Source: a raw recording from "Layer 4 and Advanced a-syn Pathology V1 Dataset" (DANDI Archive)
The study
Alpha-synuclein preformed fibrils, which seed Lewy-like aggregates, were injected into mouse primary visual cortex (V1), and neuronal calcium was imaged there in vivo months later. The collection was made to follow activity in layer 4 (Scnn1a-Cre:GCaMP8s mice, 3-6 months) and at advanced pathology (Thy1-jRGECO1a mice, 11-13 months).

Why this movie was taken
It is one of many runs, a spontaneous-activity run in live Thy1-jRGECO1a mouse 1222, 11 months after injection. The file does not say whether this mouse got fibrils or was a control. Two-photon imaging of jRGECO1a, a red calcium indicator in excitatory neurons that brightens when they fire; it does not label aggregates. Left: fluorescence, fixed contrast. Right: same field, dF/F above each pixel's 30th percentile in this clip, black 0% to white +49%; fine speckle is noise, embossed edges are tissue motion. The clip is 0-59.6 s, 150 frames, about 0.4 s apart, from raw frames 2360-2959 of 3000 (10 Hz), four averaged per frame, rigidly aligned and smoothed in space and time, so brief or weak events may be blunted. No bleaching correction. Scale not recorded; the view may be rotated or mirrored. The clip was not chosen for its content and may be uneventful.

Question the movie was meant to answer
Without a stated stimulus, does calcium fluorescence change in this field, and if so where, when and how much?

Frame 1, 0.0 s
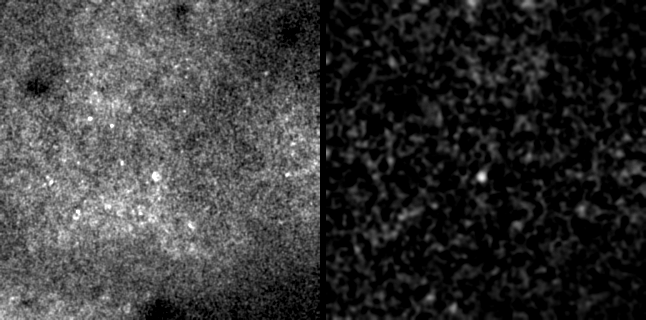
This is the visual cortex of a live, aging mouse, where excitatory neurons carry jRGECO1a. When such a neuron fires, voltage-gated channels admit calcium, the indicator binds it and brightens, and fluorescence then falls as calcium is pumped out and released from the sensor. In Thy1-jRGECO1a lines that fall is fast, with mean half-decays of 0.11-0.18 s after visual responses (PMC6181368), so signal lasting longer usually means continued firing, stretched here by the averaging. Without a stated stimulus, firing reflects recurrent cortical input, arousal and movement. In other work, cortex seeded with alpha-synuclein fibrils showed more spontaneous activity and synchrony (PMC8643497), but this animal's treatment is unknown and aggregates are unlabelled, so this run can only show which neurons are active and when.

The tissue is mostly a dim haze, probably neuropil of intermingled dendrites and axons, with scattered small bright bodies. Some could be somata or processes cut in cross-section; others may be lysosomal jRGECO1a or lipofuscin, both known to make steady bright puncta. The dark patches are probably blood vessels, which exclude the indicator.

At this moment the network looks quiet except for one compact body near the middle, probably a soma, which is bright and well above its own baseline in dF/F. It is probably in a calcium transient that began before the clip. Its neighbours, equally visible in fluorescence, show no comparable rise, so there is no population-wide event.

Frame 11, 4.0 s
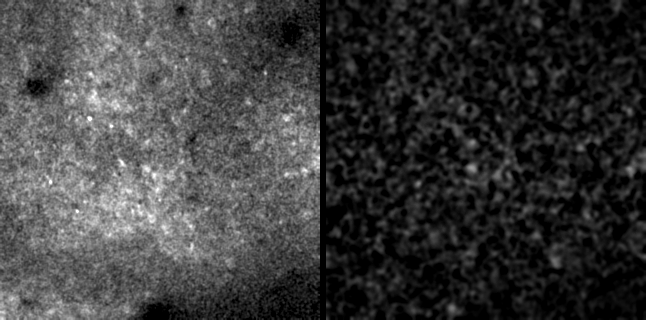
The network stays sparse: single cells brighten at different moments, and the neuropil is flat until a first weak lift of about 3% at 4.0 s. The central body is strongest at 0.4-0.8 s, weaker by 1.2 s and near baseline at 2.0 s, a decline that suits a calcium transient ending as calcium is cleared. A body almost touching it appears at 1.2 s, is strongest at 1.6-2.4 s and has lost nearly half its signal by 2.8 s. These may be two neighbouring excitatory neurons, or two parts of one cell, active in succession; this pair alone does not show that one drives the other. A body farther up rises weakly at 0.8-1.2 s, and one low in the field at 2.8 s, weakening by 3.2 s.

The central pair then repeats its order: the first body returns at 3.2 s and the second at 4.0 s. Steady puncta keep their contrast through 3.6 s, so a second round of firing explains the first body's return better than a change of focus. At 4.0 s those puncta dim by about a tenth as the tissue shifts slightly, so movement is a caution for that moment only.

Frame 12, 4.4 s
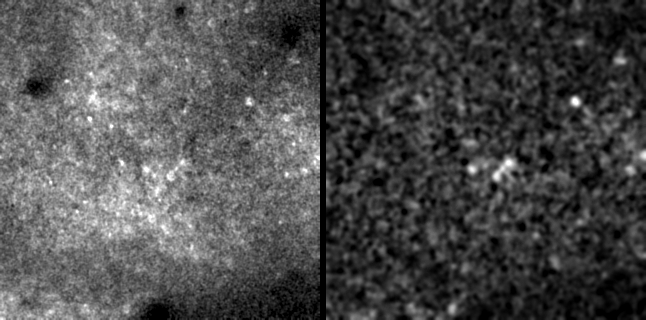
A field-wide rise in calcium begins, the first population-level event of the clip. The neuropil haze climbs from baseline at 3.6 s to almost 9% dF/F at 4.4 s, and every part of the field takes part. Mixed axons and dendrites make up most of that haze, so their joint rise suggests many synaptic inputs arriving together; arousal or a body movement could cause it, but neither is recorded.

Within it, several separated structures brighten much more. A compact body in the upper part of the field, barely visible at 4.0 s, becomes one of the brightest, and others rise at the near edge of the same side. Near the middle, two bodies joined by a thin bridge rise as a unit, with a third beside them. The joined pair looks like a short stretch of one process with swellings, probably a dendrite filling with calcium.

The tissue also shifts very slightly and steady puncta dim by about a tenth. A depth shift should not raise the whole neuropil, however, and vessel interiors rise far less than tissue, which argues against a change in illumination. Calcium is the better explanation for the broad rise, with movement a smaller contributor at single sites.

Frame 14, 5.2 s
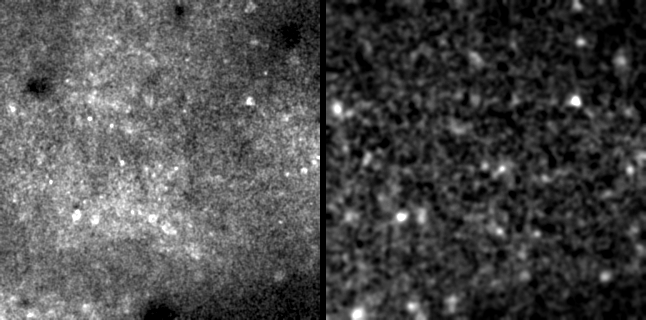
The population event peaks and spreads to more cells. The neuropil reaches about 11% dF/F at 4.8 s, raised in every part of the field, and still stands at 8% at 5.2 s, while the compact bodies clearly above that haze roughly double from 4.4 s to about 35. Synaptic input is therefore broad, yet only a minority of bodies rise strongly, as expected if most neurons receive the input without firing enough to be seen.

Recruitment is staggered. The joined central pair holds its signal to 4.8 s and weakens by 5.2 s, while the upper body that rose with it stays bright. A body at one edge builds over two steps, a cluster in one lower corner comes on at 4.8 s, and two neighbours in the lower part of the field, barely visible at 4.8 s, brighten by 5.2 s, one strongly. They are probably excitatory neurons or thick processes; a rise within 0.4 s suits a burst of spikes opening calcium channels.

Steady puncta stay in place at nearly full contrast, so a depth shift large enough to exchange these structures is unlikely. Whether the new pair decays over the next second is a useful further test.

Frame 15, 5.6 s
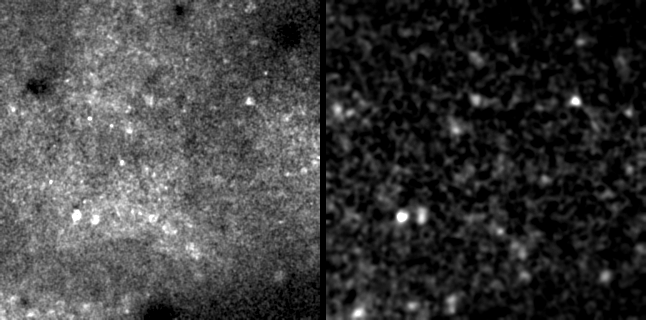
The population event is ending in the neuropil while a few cells stay loaded. The haze falls from 8% to about 3% dF/F within 0.4 s, as expected when shared synaptic input stops and calcium clears from fine axons and dendrites. Thin processes clear calcium quickly and this indicator unbinds fast, so no depth shift is needed to explain the drop.

Against it, the two neighbours in the lower part of the field still gain signal: the stronger one broadens into a saturated spot and its elongated partner brightens clearly. A rise spread over 0.4-0.8 s suggests continued spiking that admits calcium faster than the cells clear it, though frame averaging would also stretch a brief burst. Their shared timing fits common input, or two parts of one neuron; the frames cannot separate these.

The central joined pair is now near the haze level and the edge body is fading, while the upper body and the lower-corner cluster persist. Two fainter bodies above the centre strengthen. Different sites therefore leave the event at different times, the lower pair among the last, and its decay test is still open.

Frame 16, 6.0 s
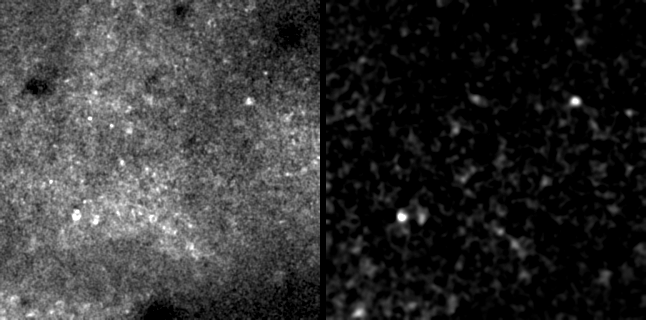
The population event is over in the neuropil, and a few late cells outlast it. The haze is back to about 1% below baseline, 1.2 s after its peak near 11%, so the broad input was brief. Steady puncta have kept their contrast, which makes waning input a better reason for the fall than a depth shift.

The lower pair of neighbours is now diverging. The stronger body stays saturated in dF/F, while its elongated partner loses about a third of its signal. The partner is probably already clearing calcium faster than it enters, while the stronger body is either still firing or took in a larger load. Unequal decay fits two separate neurons, or two compartments of one cell, better than a single uniform signal; shared input could still have started both.

The small bodies at the edge and above the centre fade with the haze. The upper body, bright since 4.4 s, still holds, and one body in the lower corner remains strong. Activity is now confined to these few sites, which suggests that some neurons fire on after the common drive has gone.

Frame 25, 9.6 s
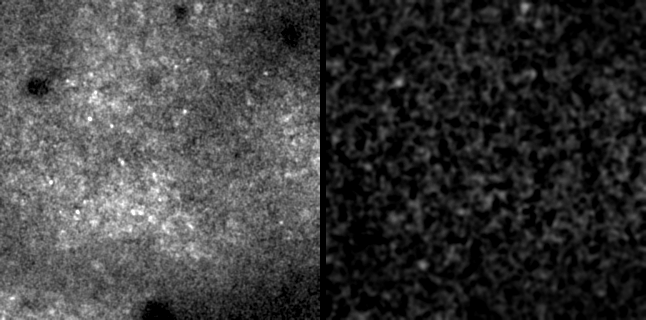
The network turns over locally after its population event and then goes quiet. The neuropil undershoots to nearly 3% below baseline at 6.4 s and recovers over the next two seconds or so; reduced input after a burst, or a blood-volume change, could do this. The upper body, bright since 4.4 s, holds to 6.4 s and is gone by 7.2 s, when another body nearer the middle of the upper field has brightened. That newcomer stays strong at 8.0 s, then fades through 8.4 and 8.8 s to baseline by 9.6 s, a graded decline that fits calcium clearance from one excitatory neuron or thick process after its spiking slows.

The stronger lower body is not a single transient: it drops by 6.4-6.8 s, stays low at 7.2 s, returns to nearly its earlier strength at 8.0-8.4 s and fades again from 8.8 s. Steady puncta hold their contrast throughout, so a second burst is more likely than the body leaving and re-entering focus.

By 9.6 s no strong focal signal remains, while the haze has risen weakly and broadly to about 3%; no synchronous burst of cells accompanies it so far.

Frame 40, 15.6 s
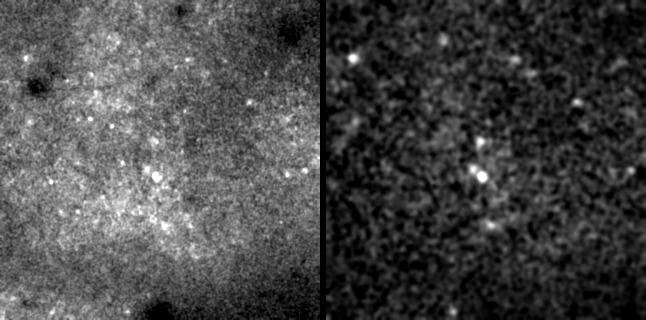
The network leaves its quiet spell with a modest neuropil lift, passes through single-cell activity, and then enters a second field-wide rise. At 10.0 s the haze reaches about 6% dF/F across the field; a cluster at one lower corner and scattered peripheral bodies rise with it, and the cluster shrinks to one body that is fading by 12.8 s. A single body left of centre is strong from 12.8 to 14.0 s, still clear at 14.4 s and gone by 15.2 s. Steady puncta around it barely change, so this is one of the better candidates for a true calcium transient: probably sustained firing in an excitatory neuron or thick process, then clearance.

As it fades, the larger body of a central pair begins to rise at 14.4 s and saturates in dF/F by 15.6 s; its near-touching partner rises faster, peaks at 15.2 s and is already weaker at 15.6 s. Bodies above and below them and several distant ones are also up. By 15.6 s the haze has reached about 7% and is raised in every part of the field, so broad synaptic input is building again, perhaps with arousal. The central cells lead that rise by about a second.

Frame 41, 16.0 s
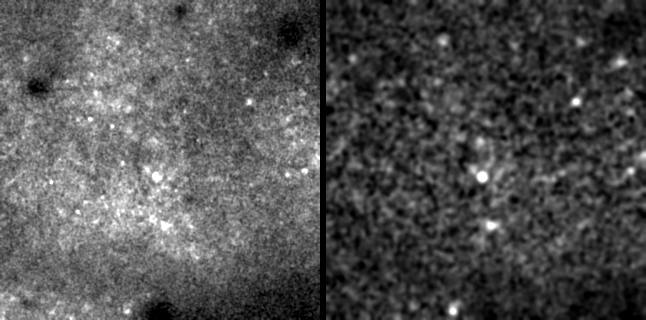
The second population event is growing. The neuropil climbs from 7% to about 10% dF/F in 0.4 s, with every part of the field raised, and the number of compact bodies standing above it rises too. Broad input is therefore still increasing and drawing in more excitatory neurons.

As at the first event, cells join and leave on their own schedules. The larger central body stays saturated in dF/F while its near-touching partner drops sharply, and the body above them weakens as the one below strengthens. Two distant bodies, one toward the upper side and one at the lower margin, also climb, and a new signal appears at one edge. Where the rise continues, excitatory neurons or thick processes are probably still admitting calcium faster than they clear it. The pair's divergence, like that of the earlier lower pair, suggests separate cells or compartments.

A strong body in the opposite upper corner loses over half its signal within 0.4 s. This indicator can do that by clearance alone, since its half-decay in these mice is under 0.2 s (PMC6181368). The tissue shifts by a fraction of a cell, but most steady puncta keep their contrast, so focus loss is not the leading explanation.

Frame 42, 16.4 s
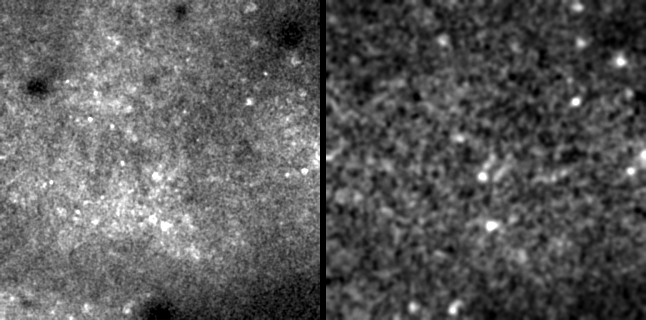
The second population event reaches its neuropil peak, the largest broad rise so far. The haze stands at about 13% dF/F, between 10% and 16% in every part of the field, while vessel interiors rise much less. That pattern fits calcium in the axons and dendrites of many excitatory neurons, driven by widespread input; a movement or arousal change could trigger it, but no behaviour is recorded.

The larger central body remains strong but is slightly smaller in dF/F, the first hint that its calcium may be falling after about 1 s near maximum. Its near-touching partner and the body above are now lost in the raised haze, while the body below stays strong. Several peripheral bodies gain signal, mainly toward the upper corner on the far side, and a second body appears at the lower margin. These are probably excitatory neurons recruited later than the central ones.

Short elongated segments emerge beside the central body and at one edge. They could be dendrites filling with calcium, as a broad synaptic event would produce. Fine puncta hold nearly full contrast, so a small displacement may alter details but cannot account for the field-wide rise.

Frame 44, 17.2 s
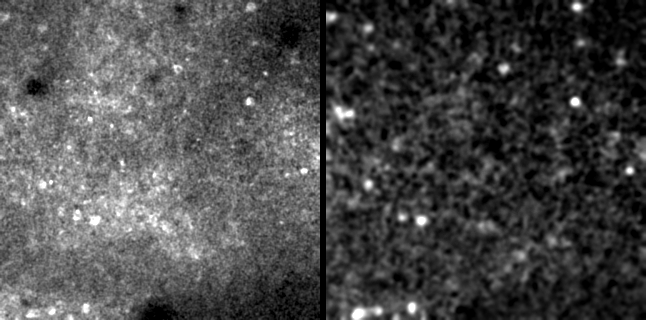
The population event turns over from early to late cells as the neuropil begins to fall. The haze is still about 13% at 16.8 s and drops to 8% by 17.2 s, as expected when shared input stops and fine processes clear their calcium. The larger central body leaves in steps, still above the haze at 16.8 s and low at 17.2 s; with a half-decay below 0.2 s in these mice (PMC6181368), the indicator allows such a fall once firing ends. The body below it fades in two steps as well.

As these disappear, a pair in the lower part of the field, a cluster at the opposite edge and bodies in one lower corner brighten. These sites also lit during the first event, and again they come after the central and far-side bodies. A repeating order suggests that neurons are recruited in succession by a common drive. The tissue does slip back by a fraction of a cell here, but steady puncta hold their contrast, so exchange by a depth shift is less likely.

Two bodies on the far side stay bright and in place, probably still firing.

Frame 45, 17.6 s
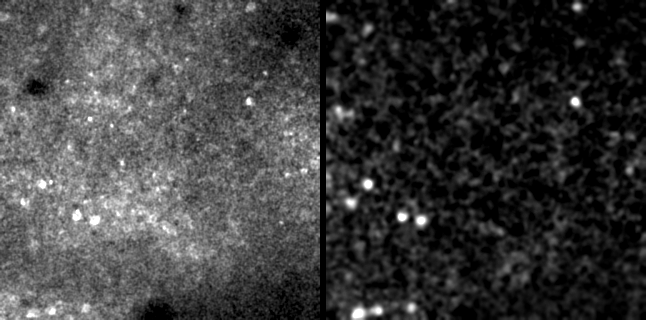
The broad input is dying away while late-recruited cells reach full strength. The neuropil falls from 8% to about 3% dF/F, much as it did at 5.6 s. Neighbours in the lower part of the field gain signal against it: the weaker member of the lower pair catches up with its saturated partner, a body farther toward the near edge strengthens, and another beside it rises steeply from a weak start. These are probably excitatory neurons or thick processes that keep firing, perhaps through shared local input.

A small ring-like body in the upper field and one at the far edge lose most of their signal in the same 0.4 s, and the edge cluster dims. They may simply have stopped firing, since this indicator clears fast enough. Steady puncta are at full contrast, so uneven depth movement is a weaker explanation. One far-side body holds steady and several in the lower corner stay bright.

The lower pair was also late, and outlasted the haze, in the first event. The four lower bodies now offer a test: staggered, graded decay would favour separate calcium transients, joint abrupt loss would favour motion.

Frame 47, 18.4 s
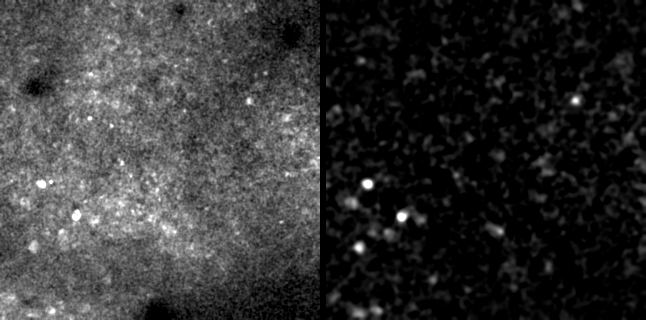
The population event has ended in the neuropil, now just under its baseline, and only stragglers stay active. The four lower bodies split rather than falling together: one member of the pair and the body farther toward the edge stay saturated in dF/F, while their respective neighbours fade through 18.0 s and are weak by 18.4 s. That staggered, graded decline is the outcome I said would favour calcium, with two excitatory neurons or thick processes clearing it as the other two stay loaded. The far-side body, steady in place for seconds, also begins to dim. The cluster at the lower margin fades as a new body below the four rises from near baseline to strong, probably a further neuron starting to fire. Steady puncta keep full contrast, so drift in depth is not needed to explain this exchange.

Looking back over both events, 22 of the 37 sites active in the first rose again in the second, and their onsets fell in a similar order. The tissue slipped in opposite directions in the two events, so a return to one position cannot easily explain this. A shared drive recruiting overlapping cells in sequence is the better guess.

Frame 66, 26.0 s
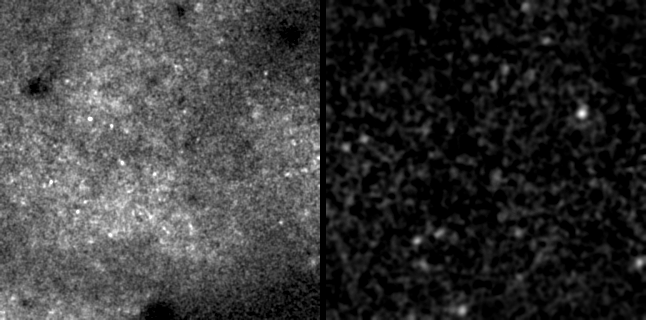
The local activity in the lower part of the field winds down, leaving the network sparse and mostly quiet by 26.0 s. The most persistent body stays saturated in dF/F to 20.0 s, falls to about half at 20.8 s, recovers fully at 21.6-22.0 s and is near baseline by 23.2 s, when a close neighbour is strong. At 20.4-21.2 s it looks ring-like in fluorescence, as a soma would if the indicator is kept out of its nucleus, so it is probably an excitatory neuron. The ring stays in place through the dip and recovery, which favours repeated bursts over a loss of focus.

The other body that had stayed saturated behaves alike: it sags at 19.6 s, is strong again at 20.4 s and fades by 21.6 s. Steady puncta hold their contrast meanwhile, so the graded decays seen at 18.4 s remain credible as calcium clearance.

A body at the far edge rises by 22.8 s, during a weak neuropil lift of about 2%, and persists in place to 26.0 s, a good candidate for sustained firing. Another far-side body rises at the same time and strengthens to its peak at 26.0 s. No field-wide event of the earlier size occurs.

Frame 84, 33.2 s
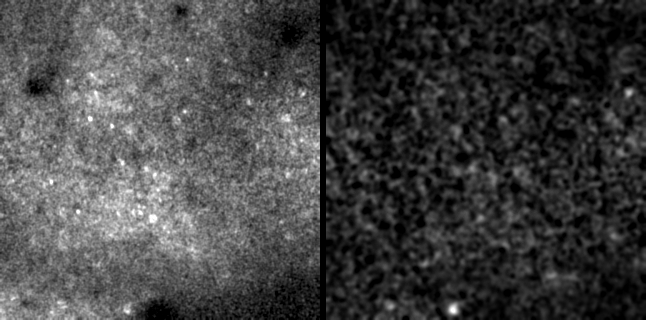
The network stays sparse for several seconds, then the neuropil lifts across the field at 33.2 s. The two far-side bodies bright at 26.0 s are low by 27.2 s, a graded loss that calcium clearance would give. A compact body in the lower part of the field is strong from 26.4 to 27.2 s, weaker in the same place at 28.4 s and gone by 29.6 s. While it fades, fine puncta hold steady, so this is probably a calcium transient in one excitatory neuron or thick process. At 30.4 s two bodies fire clearly: the smaller of the central pair and the body left of centre that was active at 12.8 s. Only faint sites follow until 32.4 s.

At 33.2 s the haze is about 5% dF/F above baseline, raised in every part of the field and most in its central and lower parts, while one lower-margin body brightens strongly. Diffuse synaptic input, perhaps with arousal, could raise neuropil calcium without many cells bursting. A body below the centre, bright at rest, gains over 20%, as it did more weakly at the two large earlier lifts. Puncta dim by about a tenth as the tissue slips slightly, so movement accompanies the onset.

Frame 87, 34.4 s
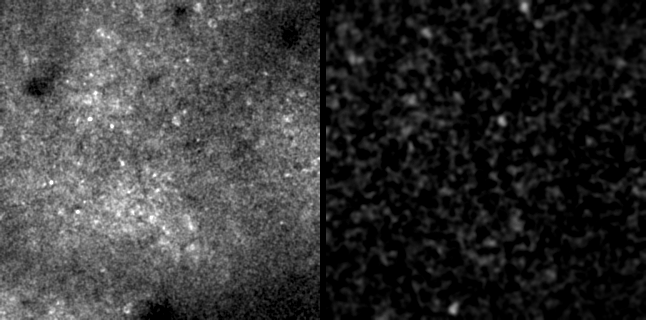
The neuropil lift proves brief: the haze peaks at about 6% dF/F at 33.6 s, falls to 4% at 34.0 s and is near baseline by 34.4 s. This is a smaller version of the two large population events, again raised in every part of the field, and a short wave of synaptic input would explain it. A few bodies rise and fall around it. One just above the centre climbs from a weak start at 33.2 s, peaks at 34.0 s and is weaker at 34.4 s. Another in the lower part of the field peaks at 33.6 s and is nearly gone by 34.4 s, while the lower-margin body holds until 34.0 s and then dims. These staggered courses suit separate excitatory neurons or thick processes loading and clearing calcium.

The tissue slips slightly at the onset, but steady puncta regain full contrast by 34.4 s while the cells are still changing, so movement explains little of their later course. A small slip before a broad lift is what a twitch or posture change would give, and such movements are known to drive spontaneous brain activity (PMC8802326). Here that remains a guess, since behaviour was not recorded with these frames.

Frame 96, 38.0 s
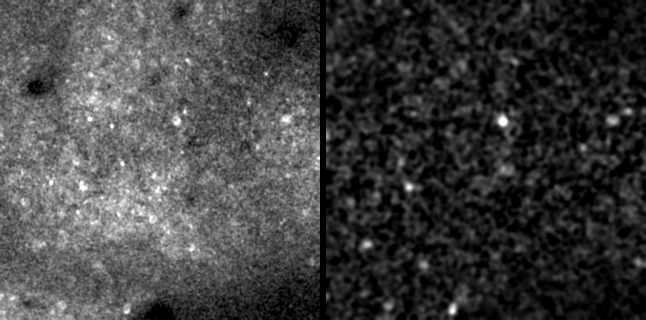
The network falls quiet, then several sites brighten one after another as the neuropil lifts again. The haze sinks to about 2% below baseline at 36.0 s, and a short body in the upper field fades from 35.2 s toward baseline by then, as calcium clearance would allow. A body on the far side is then strong at 36.8 s, its close neighbour joins by 37.2-37.6 s, and both weaken by 38.0 s. This staggered onset suits two excitatory neurons or processes loading calcium separately.

By 38.0 s the haze is nearly 5% above baseline and raised in every part of the field. The body just above the centre saturates in dF/F within 0.4-0.8 s, and the lower-margin body is back. Both were also bright during the 33.2-34.0 s haze lift, so recurring shared input, perhaps arousal, may recruit the same cells. The tissue again slips slightly as the lift begins and puncta dim by less than a tenth, so movement may contribute at single sites. The network-level change is weaker than at 4.8 or 16.4 s, and only a small group of cells joins it strongly.

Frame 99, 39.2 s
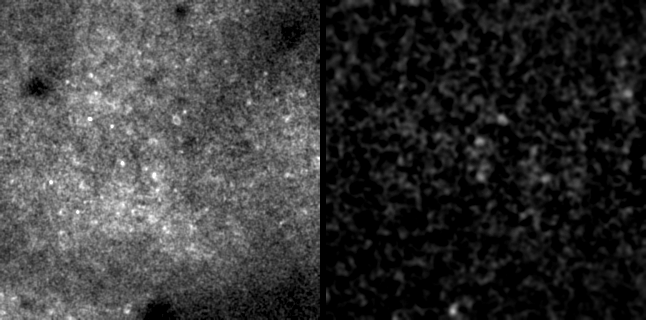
The network winds down from its brief co-activation, each site on its own schedule. The body just above the centre stays saturated in dF/F to 38.4 s, then falls at 38.8 s and is weak by 39.2 s. As it dims it stays in place as a thin ring, as expected of a soma with little indicator in its nucleus. This is therefore probably an excitatory neuron clearing calcium after a burst, and one of the better candidates so far. A change from filled spot to ring could also mean focus moving from the soma's cap to its middle.

A body lower in the field peaks at 38.4 s and is gone by 39.2 s, while the far-side pair and another lower body fade sooner. The neuropil haze subsides again, especially in the lower field, so background input may be waning. Faint bodies newly visible below the ring keep a small depth shift possible, although many fine puncta hold steady.

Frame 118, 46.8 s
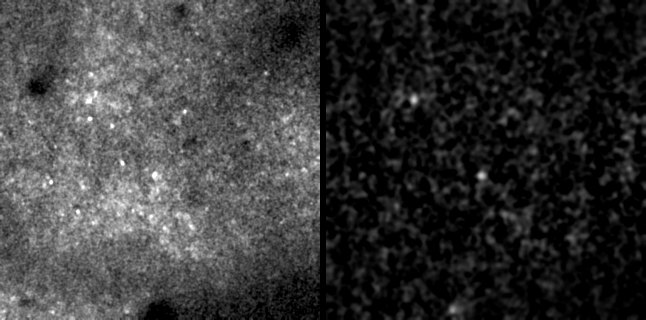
Single neurons dominate this interval, each firing in repeated bouts. The longest is near the vessel by one side of the field. A body there is weak at 41.6 s, lost in the background at 43.2 s, then jumps to saturation in dF/F at 44.0-44.4 s with fainter neighbours. It falls to about half at 45.2 s, rises again at 45.6 s and is weaker but present at 46.8 s. It stays in place beside a steady punctum, so it is probably an excitatory neuron or thick process firing several bursts, with calcium partly cleared between them.

The ring-like soma also fires again: it brightens at 40.0-40.4 s, then both its signal and its ring vanish by 41.6 s. The punctum touching it keeps its brightness, so the soma probably did not leave focus. jRGECO1a is dim at low calcium, and a soma that has cleared its calcium can sink into the haze.

Elsewhere, single lower bodies take turns. The haze dips at 41.6 s, lifts weakly to about 2% at 43.2 s, when the lower-margin body brightens, and is low again at 45.6 s. By 46.8 s it is rising, and a central body and the lower-margin body have brightened.

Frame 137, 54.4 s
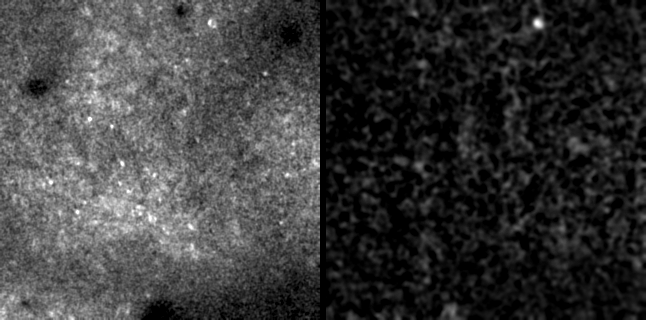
The network passes from a short regional co-activation to solitary events. Around 48.0 s the neuropil lifts by about 2-3% and several bodies along one side brighten together, as shared local input could produce; by 49.2 s nearly all are gone. The lower-margin body is bright at 46.8-47.2 s, as that lift begins, and fades before its peak, so it still fits a cell recruited early by recurring input.

Single bodies then saturate in dF/F in turn. One beside the side vessel is strong at 50.0-50.4 s with a faint tail, probably a soma with its proximal dendrite loaded with calcium, and fades through 50.8 s to near baseline by 51.6 s. Another is strong at 51.6-52.0 s, where a member of the 48.0 s group stood, and is lost by 52.8 s. It is also one of the lower bodies that stayed saturated at 18.4 s, so the same neuron or process fires repeatedly. Nearby fine puncta hold meanwhile, and both decays are graded, which favours brief bursts over a shift in focus.

After quiet at 53.2 s, a crescent-like body, probably a soma, saturates in the upper field at 54.0-54.4 s as the haze lifts weakly.

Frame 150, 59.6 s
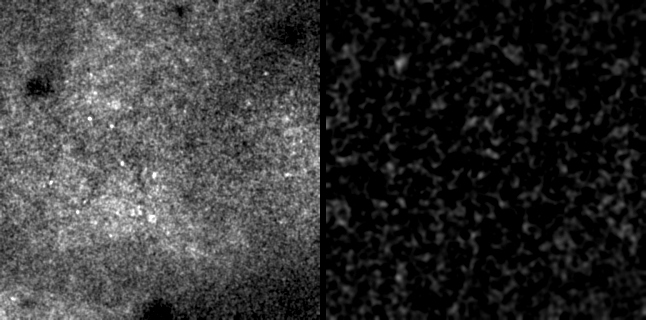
The network runs through one more broad lift and two weaker ones before ending quiet. The crescent-like body drops to a low level by 55.2 s but leaves a faint ring in place, so it is probably a soma still in focus that has lost calcium signal. Meanwhile the haze reaches nearly 5% dF/F at 54.8-55.2 s, the lower-margin body brightens with it, and a body above the centre saturates in dF/F by 55.2 s. That body stays strong at 56.0 s, weakens at 56.8 s and is lost by 57.6 s. Its graded fall beside a steady punctum makes it a good candidate for calcium clearance in one excitatory neuron.

Three lower neighbours peak near 56.0 s and fade by 56.8 s. They are three of the four that were active together at 17.6 s, so shared input to a recurring group is likely. A body below and right of them in the lower centre then saturates at 57.6 s and fades by 58.8 s; puncta dim by about a tenth there, so movement is a caution. The lower-margin body returns at 58.4 s on a 2% haze lift.

By 59.6 s only one weak upper body stands out. Pathology cannot be inferred.

